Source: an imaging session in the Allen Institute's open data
# The busiest cells in this patch of visual cortex fire between the pictures

A mouse watched eight well-learned photographs flash on and off for an hour. In one small patch of her primary visual cortex, two excitatory neurons produced more than half of all the detectable activity, and the photographs switched both of them off. They fired in the blank half-second between flashes, and went on firing when a flash failed to come. Yet they were far from indifferent to the pictures: their activity in the blank varied about tenfold or more with the picture that had just vanished.

Their neighbours held a second surprise. One cell seemed to announce that the mouse was about to run, but largely because this mouse flicked her eye to one side as she set off. What these neurons reported depended on the picture, on the time since it disappeared, on locomotion and on where the eye was pointing.

## The circuit and the experiment

The cells lay 175 micrometres deep, in layer 2/3 of primary visual cortex. Excitatory neurons in this layer combine input from the eye, relayed through the thalamus and layer 4, with feedback from other cortical areas, and pass the result to higher visual areas. Local inhibitory neurons control when they can fire. Two kinds matter here. Somatostatin cells inhibit the excitatory cells, and VIP cells inhibit the somatostatin cells, so VIP activity can release the excitatory population. Neither kind was recorded.

The mouse, a six-month-old female, was bred to make the calcium indicator GCaMP6f in her excitatory neurons. She had been trained to lick when a repeating picture changed, and had met these eight pictures in 58 earlier sessions. This was her first session watching them with the reward spout withdrawn. Each flash lasted 250 ms and was followed by 500 ms of blank grey. The picture changed 351 times, and 188 flashes were omitted. Five minutes of blank screen came before and after, and ten showings of a 30-second film ended the session. She ran on a disc, by choice, for 56% of the picture hour.

The field was dim and yielded only 50 putative cells. A "transient" below means a calcium rise of at least five times the noise, probably a burst of spikes. Imaging of this kind often detects fewer than 10% of single spikes (Huang and colleagues, 2021), so a quiet cell need not be a silent one. "Activity" means the calcium signal with the indicator's slow decay allowed for. Most findings describe a handful of individual neurons in one animal. They show what such cells can do, and say little about how common they are.

## A few cells divide the cycle between them

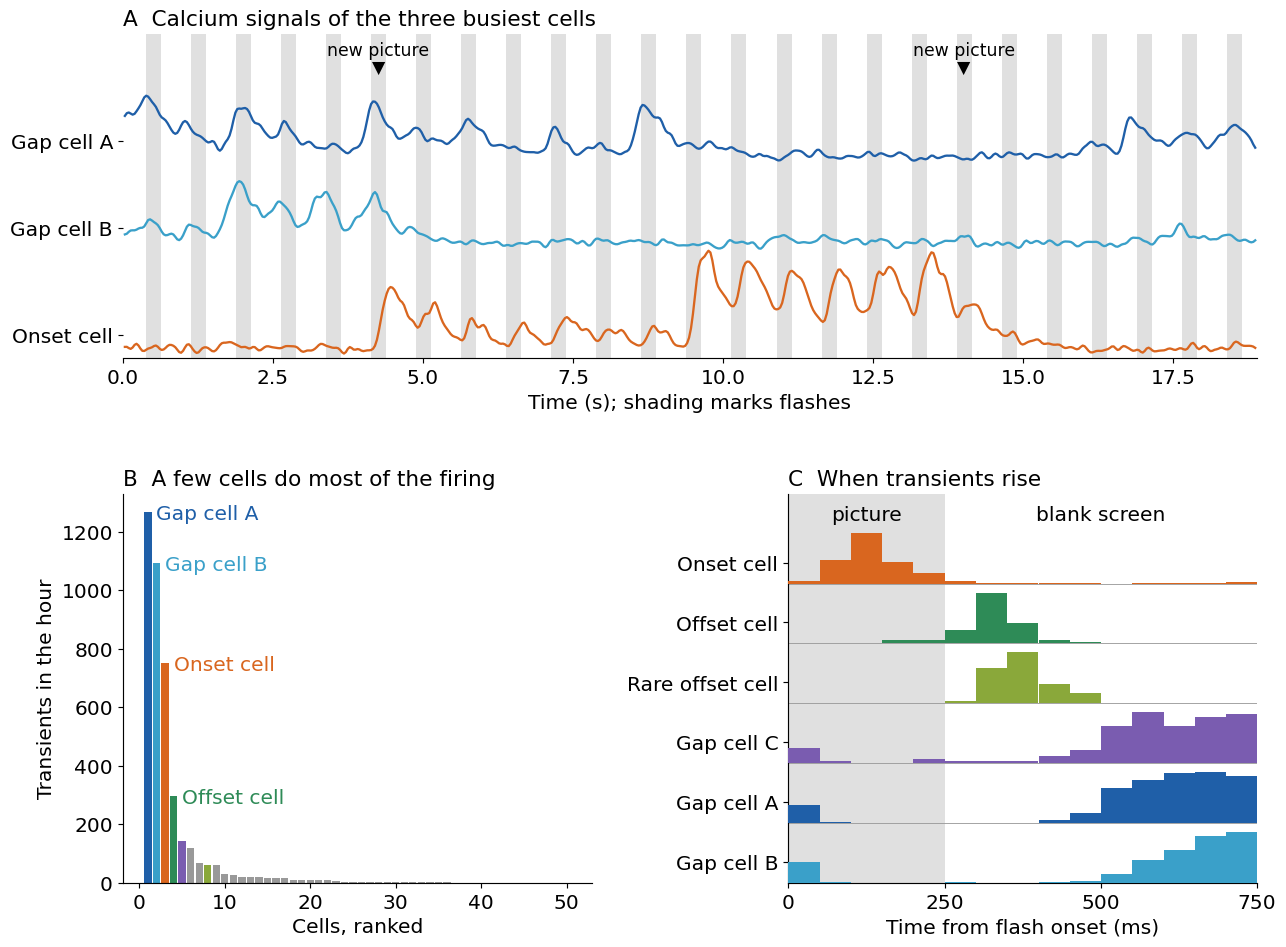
The population produced 4,097 transients in the picture hour. The median cell contributed three, and 14 cells contributed none. The two leaders, called gap cells A and B here, produced 1,266 and 1,093, together 58% of the total. The top four cells produced 83%.

Twenty cells had ten or more transients, and 15 of these favoured one part of the 750 ms cycle. Eight fired during the picture. The strongest of them, the onset cell, answered almost only two of the eight pictures, with transients rising about 130 ms after they appeared. Two offset cells fired about 80 and 110 ms after the picture disappeared. The remaining five, one probably a cluster of dendrites, fired late in the blank. Gap cells A and B typically rose 640 and 680 ms into the cycle, and a weaker gap cell, C, at 620 ms. Because calcium lags behind firing, their signals crest during the next flash.

Picture-driven cells were therefore the largest group, but gap cells did most of the detectable firing. Their timing was real. A trace of screen light reaching the microscope marked each flash and confirmed the clock to within one frame, about 32 ms. The late rise was also some 25 times larger in gap cells A and B than in the tissue around them.

Familiar pictures are known to recruit fewer excitatory cells than novel ones in this task (Garrett and colleagues, 2020). Long training may thus have thinned the picture responses and left the gap cells prominent. The dim field must also have favoured cells that fire large bursts.

## Pictures silence the gap cells, and omissions let them continue

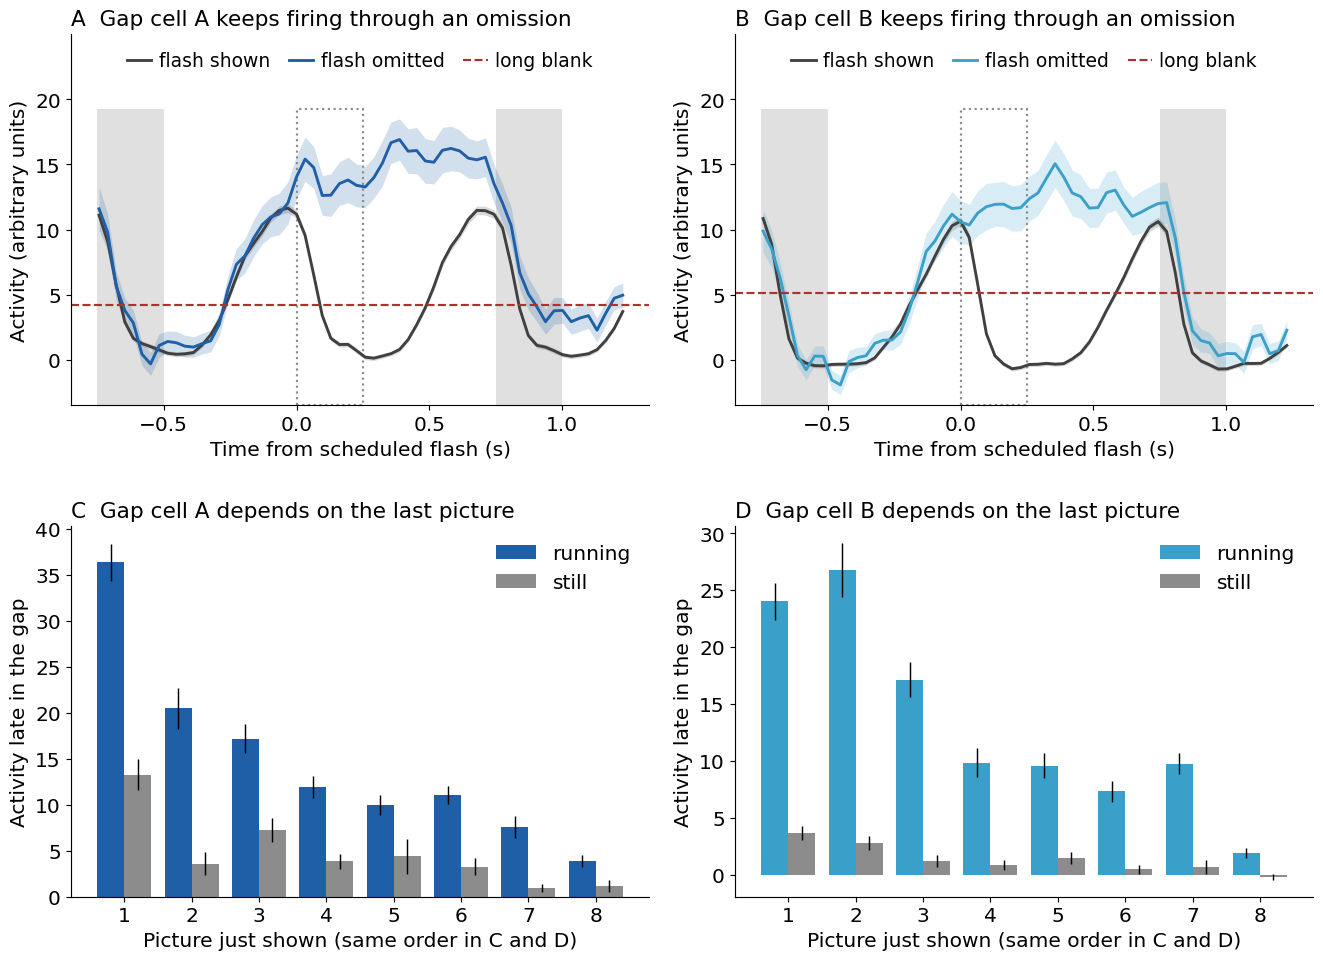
Each flash cut off the activity of gap cells A and B within about 100 ms. Between 120 and 470 ms after a picture appeared, cell A showed a detectable burst on 0.5% of flashes and cell B on 0.2%. In equal stretches of the long blank screen, the figures were 9% and 12%. Pictures therefore pushed these cells far below their spontaneous level. Activity was halfway back to its peak about 0.3 seconds after the picture ended.

When a flash was omitted, the same time window held a burst on 40% and 34% of occasions. These two cells supplied most of the extra activity during omissions. Among the other 48, a small rise in gap cell C was outweighed by the missing picture responses. The faint glow of the surrounding tissue rose too, so unresolved cells or axons may share the pattern.

This could be taken for a signal that an expected picture is missing. The time course argues for something simpler. On average, most of the climb was over before the flash was due, although it came later after some pictures. Activity then drifted up by a further 35% in cell A and 17% in cell B, and held until the next real picture ended it. An omission mainly showed what the cells do when nothing interrupts them. Electrical recordings in this task likewise found that visual cortical firing ramps straight through an omission (Nitzan and Buzsáki, 2025).

The cells did more than return to rest, however. Their omission plateau was 3.5 and 2.5 times their level on the long blank screen, and the excess remained when only running periods were compared. Recent pictures left them more active than a blank screen alone did.

The probable mechanism is inhibition followed by rebound. High-contrast stimuli drive somatostatin cells and suppress VIP cells (Millman and colleagues, 2020). With familiar pictures, VIP cells ramp up between flashes and through omissions, a pattern reported to be rare among excitatory cells (Garrett and colleagues, 2020). The gap cells could be excitatory neurons that this VIP ramp releases. That link is a guess, and because the flash rhythm never varied, a rebound cannot be separated from a learned expectation of the next flash.

## Firing in the blank carries a trace of the last picture

A simple release from inhibition might be the same after every picture. It was not. Late in the gap, cell A was ten times as active after its best picture as after its worst, and cell B about sixteen times. Both differences exceeded chance (p < 0.001). The preferences were nearly the same whether the mouse ran or stood still, with a correlation of about 0.9 in each cell. From these two cells alone, a single blank interval identified the preceding picture 22% of the time on held-out trials, against 12.5% by chance.

Omissions revealed how long the trace lasted. At 0.3–0.55 seconds after the picture ended, both cells were about four times as active after their three best pictures as after their three worst. A little over a second after the picture, cell A had lost the difference, because its activity after poor pictures had caught up. Cell B still showed a 2.3-fold difference (p = 0.002), though less clearly in its large bursts alone. For cell A the picture mainly set how soon firing resumed. For cell B it may also have set the level reached.

The two cells favoured similar pictures (correlation 0.82), but they were separate neurons, several cell widths apart. Once picture and behaviour were accounted for, their flash-to-flash fluctuations correlated at only 0.13. Their preferences also resembled those of the main offset cell, at 0.75 and 0.94.

One explanation is that certain pictures leave an after-response in this part of the visual field, much like an afterimage. The offset cell would express it at once, and the gap cells only when inhibition had faded. Alternatively, some pictures may simply leave longer-lasting inhibition. Neither account needs a dedicated memory circuit.

## Running amplifies the busiest cells without changing their preferences

During running, late-gap activity was 3.1 times its standing level in cell A and nearly ten times in cell B. The onset cell's response grew 2.7-fold. Cell B was also 3.7 times as active during running on the long blank screen, so this drive did not need pictures.

Omissions showed that the two gap cells gained in different ways. Given the extra time, cell A nearly caught up at rest, and its plateau was only 1.3 times higher during running. Running seemed mainly to hasten its recovery. Cell B's plateau stayed about four times higher.

For cell B, locomotion mattered more than the picture did. Picture identity predicted 10% of its flash-to-flash variation on held-out trials, and adding running raised that to 35%. Adding pupil size instead reached only about 15%. Once running was known, neither the pupil nor sideways movement of the brain added as much as one percentage point.

The effect was not universal. Two rarely active cells, one of them itself a late-blank cell, fired almost only at rest: none of 26 transients in one, and one of 19 in the other, came while the mouse was moving.

Acetylcholine-releasing axons in visual cortex stay active throughout locomotion (Reimer and colleagues, 2016), and VIP cells are strongly engaged by running. These are plausible sources of the amplification. If running and the end of a picture both act through VIP cells, that could explain why cell B fired hardest when the two coincided.

## An eye movement makes a visual cell look like a motor cell

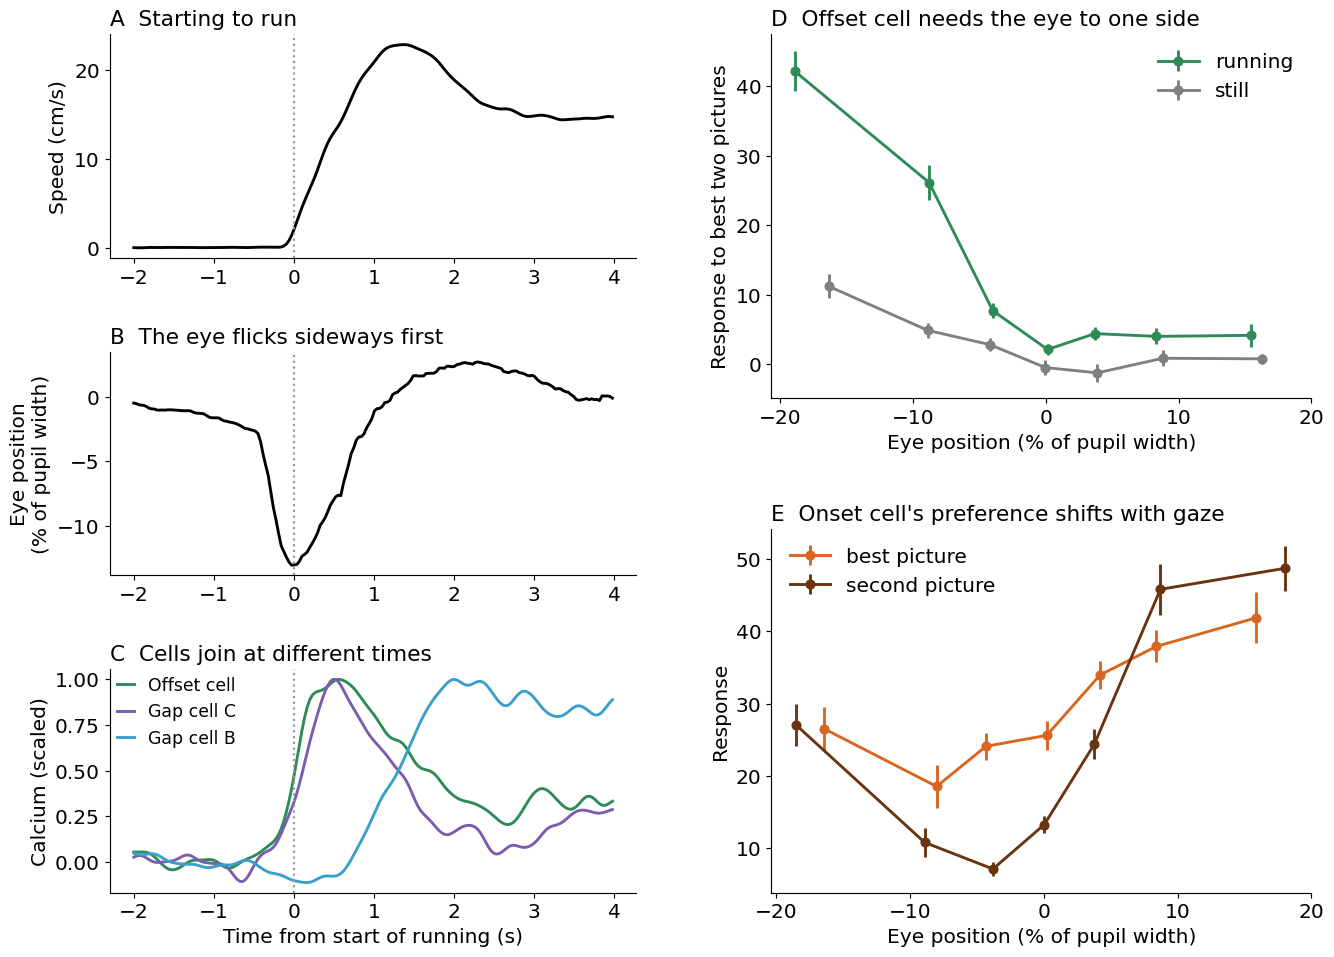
The mouse set off from rest 159 times in the picture hour, and her pupil widened by an average of 14% as she did. Around these starts the main offset cell produced 17.7 transients per minute, against 1.4 in sustained running and 2.2 at rest. Gap cell C behaved similarly, with 8.3 against 0.3 and 1.0. Gap cells A and B joined later, reaching half their running level only after about a second.

The offset cell looked like a detector of movement onset. But about 0.3 seconds before the disc turned, the eye usually jumped sideways, and it came back within about a second. It moved the same way in 107 of 149 well-tracked starts and the opposite way in 15. The typical shift was 13% of the pupil's width. Eye jumps in head-fixed mice are known to accompany attempted head turns (Zahler and colleagues, 2021), so this may have been part of her way of getting going.

That eye position was what the offset cell needed. Its response to its two best pictures was more than six times larger in the third of flashes with the eye furthest to that side. The dependence held during sustained running, at rest, and in both halves of the hour. The cell fired at 64 of the 159 starts made during pictures, but at none of 20 starts made facing a blank screen.

With eye position closely matched, its response at starts was only 1 to 1.5 times that in ongoing running. Running itself still mattered, raising the response more than fourfold at the same gaze. Starts were special mainly because they brought the favoured gaze and locomotion together.

Gap cell C was different. It fired at 10 of the 20 blank-screen starts, nearly all in the closing blank, so it probably receives a signal tied to arousal or to moving the body or eye. Noradrenaline axons, whose activity rises before walking and then decays (Reimer and colleagues, 2016), are one candidate.

The onset cell responded most with the eye turned the opposite way. With the eye central, its second picture drew 46% of the response to its best. With the eye on the onset cell's favoured side, the second picture's response more than tripled and the two became about equal. That response also doubled at the other extreme of gaze. The first figure contains an example of the main effect: near nine seconds the onset cell's response jumps although the picture is unchanged, just as the eye moves.

The likely mechanism is geometric. Each neuron sees a small part of the screen, and moving the eye slides a different piece of the photograph into that window. Some of what looks like noise or behavioural modulation in these cells is probably ordinary vision.

## Recent pictures leave a fast mark and a slow one

The onset cell responded 46% more to the first flash of a preferred picture than to late repeats (95% interval 25–72%). The whole drop occurred by the second flash. One omitted flash restored much of the loss, raising the next response by 36%. Both effects survived allowing for gaze and running. Adaptation that builds in one flash and largely recovers in a second or so would fit short-term depression of the cell's input synapses.

The gap cells showed no reliable extra response to a change of picture, and neither did the sparsely firing cells taken together. Gap cell A had a slower dependence on history. If the previous picture had been one of its three best, its activity over the second to seventh flashes of the new picture was 20% lower than after one of its three worst (p = 0.002 for the trend across pictures). The effect was undetectable after about ten flashes, or 7.5 seconds. The picture still to come had no such effect, as expected. Cell B showed no reliable reduction.

How hard cell A had itself just fired did not account for the reduction. This points, tentatively, to slow adaptation in its inputs.

The mouse still reacted to changes, although they earned nothing. When running, she briefly slowed by about 3 cm/s more after a change than after a repeat (p about 0.001), and the difference was gone within a second. Her pupil showed no detectable extra widening.

## A film reverses the roles

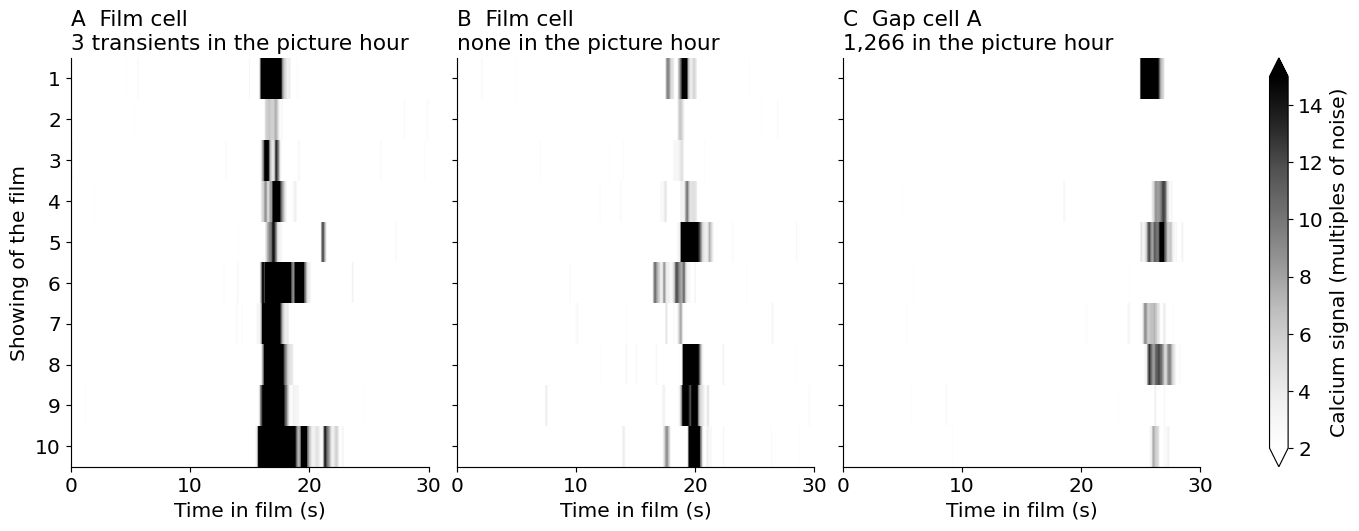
If visual structure suppresses the gap cells, a film without gaps should keep them quiet. It did. Cell A fell from 13 transients per minute on the long blank screen to 1.8 during the film, and cell B from about 20 to 1.4. The drop was as steep when only running periods were compared. Both cells had been active in the blank just before the film, which rules out gradual fading.

Cell A's nine film transients all fell within the same stretch of about two seconds. Something in that scene released it or drove it, so it is not purely a detector of blank screens.

Meanwhile, nearly silent neurons came alive. One had produced three transients in the whole picture hour, yet fired at the same moment in all ten showings. Another had produced none, and fired at its own moment in nine of ten. Sixteen cells had at least three transients during the film, compared with 8–12 in any five-minute block of pictures. The share belonging to gap cells A and B fell from 58% to 10%.

At least some of the quiet majority were thus responsive, selective neurons whose preferred features were probably missing from the eight photographs. Motion, richer content and relative novelty could each have recruited them.

## Preferences hold while response sizes wander

The two main gap cells, the onset cell and both offset cells kept their picture preferences across the hour. Their profiles in the first and second halves correlated at 0.90–0.99. Four kept the same best picture, and gap cell B swapped its top two. Gap cell C had no stable preference.

Response size was less steady. Cell B's rate fell from 21 to 12.5 transients per minute between the first and last thirds of the hour, mostly because running declined from 66% to 39% of the time. Gap cell C went the other way, tripling its rate. So did one sparse cell, which rose from four transients in the first half to 25 in the second, 20 of them for a single picture. These rises could reflect a change in excitability or a slight drift of focus.

The simplest reading is that stable connections fix which visual features matter to each cell. Gaze decides which features it is shown, while locomotion and the last few seconds of stimulation decide how much of its preference is expressed. For the two busiest neurons in this patch, it was expressed only after the picture had gone.

